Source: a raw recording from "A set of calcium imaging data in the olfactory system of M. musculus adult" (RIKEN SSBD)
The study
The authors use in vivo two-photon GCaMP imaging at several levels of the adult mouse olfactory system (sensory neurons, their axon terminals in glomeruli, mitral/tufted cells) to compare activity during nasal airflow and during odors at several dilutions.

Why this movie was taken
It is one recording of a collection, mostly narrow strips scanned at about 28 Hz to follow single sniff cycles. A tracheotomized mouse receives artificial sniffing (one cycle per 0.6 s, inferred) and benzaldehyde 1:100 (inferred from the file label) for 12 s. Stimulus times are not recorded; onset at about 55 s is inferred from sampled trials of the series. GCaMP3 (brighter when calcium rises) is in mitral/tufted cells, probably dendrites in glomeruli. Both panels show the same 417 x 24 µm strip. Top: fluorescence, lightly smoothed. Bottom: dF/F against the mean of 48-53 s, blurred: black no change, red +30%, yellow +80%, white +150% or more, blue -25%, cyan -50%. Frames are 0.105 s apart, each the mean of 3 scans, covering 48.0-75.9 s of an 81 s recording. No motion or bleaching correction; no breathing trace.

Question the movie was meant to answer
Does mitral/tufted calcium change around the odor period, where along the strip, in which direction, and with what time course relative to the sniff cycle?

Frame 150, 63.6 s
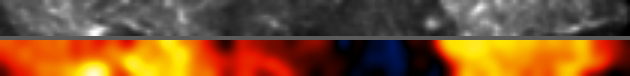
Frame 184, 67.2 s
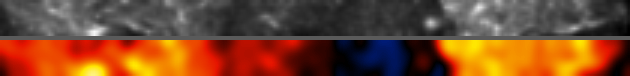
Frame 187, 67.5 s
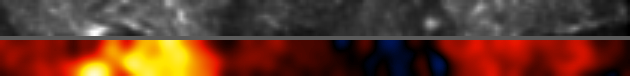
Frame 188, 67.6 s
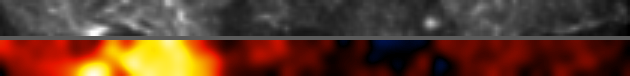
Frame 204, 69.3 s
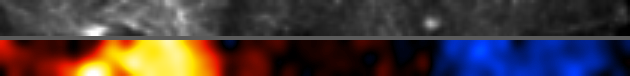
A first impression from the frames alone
Offset surge: one dendritic group climbs from about 55% to 105% as the odor-driven glomeruli collapse. Seen: within about 0.5 s of the inferred odor offset the late-recruited dendrites rise to about 105%, well above their recent crests near 71% and matching their best level during odor. Over the same interval the far glomerulus falls from about 60% to below baseline. The summary notes that repeat trials of this field show the surge. Established: offset responses in glomeruli are known but rare (about 2% of responding regions in the survey cited in the notes). Inference: odor had been limiting these dendrites through inhibition at the same time as exciting them. Concentration falling through an inhibitory or receptor-saturating range, or rebound depolarization, could give the same surge.

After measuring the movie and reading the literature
Glomerulus-like patch surges when the odor stops
In four of four repeats in one field of view, a small patch of output-neuron dendrites that an odor had slowly switched on became about a third to a half brighter when the odor appeared to end, while strongly odor-driven neighbors fell; during the odor the patch had dipped as a strongly driven neighbor peaked on each sniff, but what causes the surge is untested.

Cause is untested here: there is no drug, no sensory-terminal imaging, no blank valve and no valve trace. The simplest causal model, a fixed inhibition by the far glomerulus, failed three of its four checks.

What is seen is firm. A compact territory about 70 um across, in one field of view, climbs slowly over about three seconds of benzaldehyde and then rides near 60-80%. When the odor appears to end it rises, in 4 of 4 trials, from a mean of 63-70% to 94-98% over the next two seconds, while the far glomerulus drops from 43-53% to below baseline. Steps of that size do not occur inside the odor period (at most 7 points). Neighbouring patches A, C and far fall, the bright spot is steady, and the patch shifts by at most 0.2 pixel. Averaging three scans and blurring could smear the timing by about 0.1 s but not reverse direction; the unnormalised gray panel shows the same change.

A second regularity was missed by the first reader. During odor the territory's calcium runs upside down to the far glomerulus, peaking 283-291 ms later in a 601-ms cycle, 4 of 4 trials. The slope of that relation, applied to the far glomerulus's final fall, gives a surge of 26-33%; 28-32% is seen. That suggests a limit applied each sniff and then lifted.

The same slope fails elsewhere. At odor onset it predicts a drop of 26-37%, yet the territory rises 5-10%. As the far glomerulus adapts it predicts a rise, yet the territory falls. After the surge it predicts a 1-3% decline, against 33-38% seen. Each failure is 4 of 4. A near-floor starting level could hide the onset drop, and an independent slow drive could explain the others, but these are additions. The trial with the largest prediction also had the smallest surge.

So the likeliest account, about 65%, is slow excitation outlasting a faster odor-linked limit. Bulb inhibition is about 40%; receptor block or saturation in the nose would look the same, and an airflow change at offset is open because region D also rises slightly.

Offset responses are known: 28 of 500 output measurements showed on and off responses in PMC8474650, the nearest paper opened, and 2% of responding glomerular regions were OFF in PMC3578271. New, at most, is the pairing of an inverted sniff rhythm with an offset surge in one territory. The probable source paper could not be read and may already plot it.

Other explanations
(a) Peripheral limit: block, saturation or antagonism at B's own sensory neurons on each inhalation, relieved as concentration falls. Predicts the same antiphase and surge. Against: B climbs over about 3 s with no large fast first-sniff transient; PMC8474650 saw ON+OFF types in bulb output but not in its input recordings. No sensory terminals imaged here. About 30%.

(b) Airflow or valve change at offset, or sniffing of clean air driving B. For: D rises 3-12% at offset in 4 of 4, and after offset B keeps a smaller rhythm (1.9-3.9%) at a new phase, from 323-338 to 135-153 ms after A. Against: B had almost no rhythm in air before odor (1.1-1.5% in the three trials printed). No blank trial. About 12%.

(c) Rebound depolarisation. Against: B is already at about +60% and stays raised for seconds. About 8%.

(d) Late-phase excitation without any limit. Explains antiphase but not the step. About 8% (with an unrelated offset drive).

(e) Focus, motion, gain, light spill or processing artefact. Spot steady, shift at most 0.2 px, neighbours fall, 4 of 4 repeats; D, between the patches, lacks antiphase of similar size (amplitude 0.5-0.9%). Under 2%.

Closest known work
Nearest: PMC8474650 (passages read). Two-photon mitral/tufted glomerular output: 28/500 measurements had both on and off responses, 2/500 an off response alone, types not seen in its input measurements. Same: excited during odor plus a response at offset. Differs: repeated 3-s pulses; the passages read give no sniff antiphase. Left as possibly new: the pairing, in one territory over 4 of 4 trials, of an inverted sniff rhythm with an offset surge; the claim that one sets the other is not established.

PMC3578271 (passages read): source of the '2%'. 2% of 91 responding glomerular regions and 3% of juxtaglomerular cells were OFF; duration tests confirmed offset locking.

PMC6397952 (passages read): mitral/tufted units signalling concentration decreases; mechanism open.

PMC12236928 (preprint, passages read): mitral/tufted cells of later glomeruli suppressed by earlier ones, benzaldehyde among the odors; no offset account in the passages read.

PMC8059884 (passages read): slow facilitating responses; suppressed calcium nearly always goes with reduced glutamate, a caution against direct inhibition.

PMC3610170 (passages read): apparent offset responses from sniff bursts in awake mice; unlikely with artificial sniffing.

PMC6597857 (passages read): inhalation-linked suppression uncommon (9% MC, 2% sTC responses).

PMC7335155, PMC11908152, PMC4219419 (word searches only): no offset account found.

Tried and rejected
Rejected: focus, motion, gain, saturation, repeated frames; light spill; chance fluctuation (within-odor null at most 6.7 against 28-32). Tried and failed: one fixed negative coupling from far to B, which misses onset, slow trend and later decline in 4 of 4; rate model dB/dt. Patch A as source predicts only about half the surge (12.5-16.2%), but shared sniff timing means no source can be named.

Processing: frames average 3 scans over 0.105 s, dF/F is blurred 4 um and referred to 48-53 s, and the excerpt ends at 75.9 s. This can smear latencies by about 0.1 s, shrink sniff rhythms and hide the full decay. It cannot turn a fall into a rise: the unnormalised gray panel shows the same rise and fall. The 0.6-s rhythm has nearly six frames per cycle, so it is not aliased by this averaging; each scan is at about 28 Hz.

Printout of a check was cut off; checks cover all four trials. A fifth trial guessed by name was unavailable.

